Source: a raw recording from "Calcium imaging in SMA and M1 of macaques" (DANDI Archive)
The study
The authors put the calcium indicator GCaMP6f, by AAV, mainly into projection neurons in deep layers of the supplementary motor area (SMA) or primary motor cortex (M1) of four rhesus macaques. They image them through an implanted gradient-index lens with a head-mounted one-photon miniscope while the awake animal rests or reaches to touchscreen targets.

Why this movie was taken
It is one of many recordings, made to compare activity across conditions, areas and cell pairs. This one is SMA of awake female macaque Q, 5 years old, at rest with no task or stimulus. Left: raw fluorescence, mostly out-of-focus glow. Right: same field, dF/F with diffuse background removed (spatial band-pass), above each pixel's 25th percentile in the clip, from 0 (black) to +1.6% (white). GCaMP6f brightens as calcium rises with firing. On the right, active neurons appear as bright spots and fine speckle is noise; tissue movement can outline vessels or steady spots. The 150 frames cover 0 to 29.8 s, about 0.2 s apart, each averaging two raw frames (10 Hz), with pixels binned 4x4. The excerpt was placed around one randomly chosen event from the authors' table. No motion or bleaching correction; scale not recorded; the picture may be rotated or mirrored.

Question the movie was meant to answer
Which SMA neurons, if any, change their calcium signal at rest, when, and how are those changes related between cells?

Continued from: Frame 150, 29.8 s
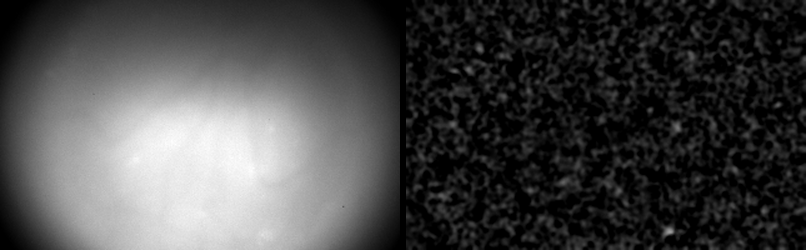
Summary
Calcium entering SMA neurons through spike-opened channels binds GCaMP6f, and clearance then dims it, so brief firing appears as a fast rise and slower fall. A few neurons at a time carry the detectable activity. An upper soma, fixed in position, fires brief bursts at 3.0, 4.2, 7.0, 8.2, 14.2, 18.0, 19.4, 23.0 and 24.6 s, with a weak one near 12.6 s. Low in the field three closely packed sources take turns. The low cell rises near 3 and 5 s, bursts strongly from 9 to 11 s, then declines slowly until about 18 s. A compact neighbour just above it bursts at 8.2 and 27.4 s, and weakly at 15.2 s. A diffuse source above both is falling at 0 s and rises at 18.4–18.6 and 24.6–24.8 s. Other sources give weak or brief rises. Few sources exceed baseline near 16–17.8 and 22.2–22.8 s, and the clip ends nearly quiet. Crescents and patches on steady raw spots are probably tissue motion. The mid-field streak fills a vessel that darkens in order along its length at about 15.4–16.4 s, so it is probably blood, not neurons.

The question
Partly answered. The upper neuron and the low sources clearly change calcium at rest: the upper cell and the low cell's neighbour together at 8.2 s, the upper cell alone at 23.0 s, the low cell's long burst after 9 s and the neighbour's burst at 27.4 s without the upper cell. Across the clip the upper neuron's trace is essentially uncorrelated with the low cell (−0.05) and its neighbour (0.03), and only weakly with the diffuse source (0.13), within what time-shifted traces give. That argues against a fixed sequence or tight coupling; loosely shared input or chance remains possible. Thirty seconds is too short for a reliable correlation, and weak sources, single spikes and unlabelled cells stay unresolved.

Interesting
1. The upper neuron often fires again 1.2–1.6 s after a burst (3.0/4.2, 7.0/8.2, 18.0/19.4, 23.0/24.6 s). Slow excitability, recurrent input or small unseen movements could produce this. Confidence is low to moderate, with four pairs. Compare longer recordings with shuffled burst times, alongside limb, eye and breathing measurements.

2. Two neighbouring low neurons seem to fire differently. After its 9 s burst the low cell's signal falls with a time constant near 3–4 s, while its neighbour and the upper soma fall in about 1 s. Tapering firing is the likely reason; different calcium buffering is another. That there are two cells is fairly certain, the cause is not. Source separation, two-photon imaging or electrical recording could decide.

3. One vessel brightens in moving stretches, then darkens from one end to the other within about a second. Red cells refilling a segment after a brief flow interruption could do this; a calibre change is possible. Confidence in a blood origin is moderate, in a stall low. A blood-plasma dye or faster imaging would test it, and whether nearby neurons respond.

4. Near-silence ends with abrupt single-neuron bursts at 18.0 and 23.0 s. Quiet could be a shared low-input state, or simply chance among few active cells. Confidence is low. Field potentials and arousal measures with more neurons could test whether quiet periods are coordinated.

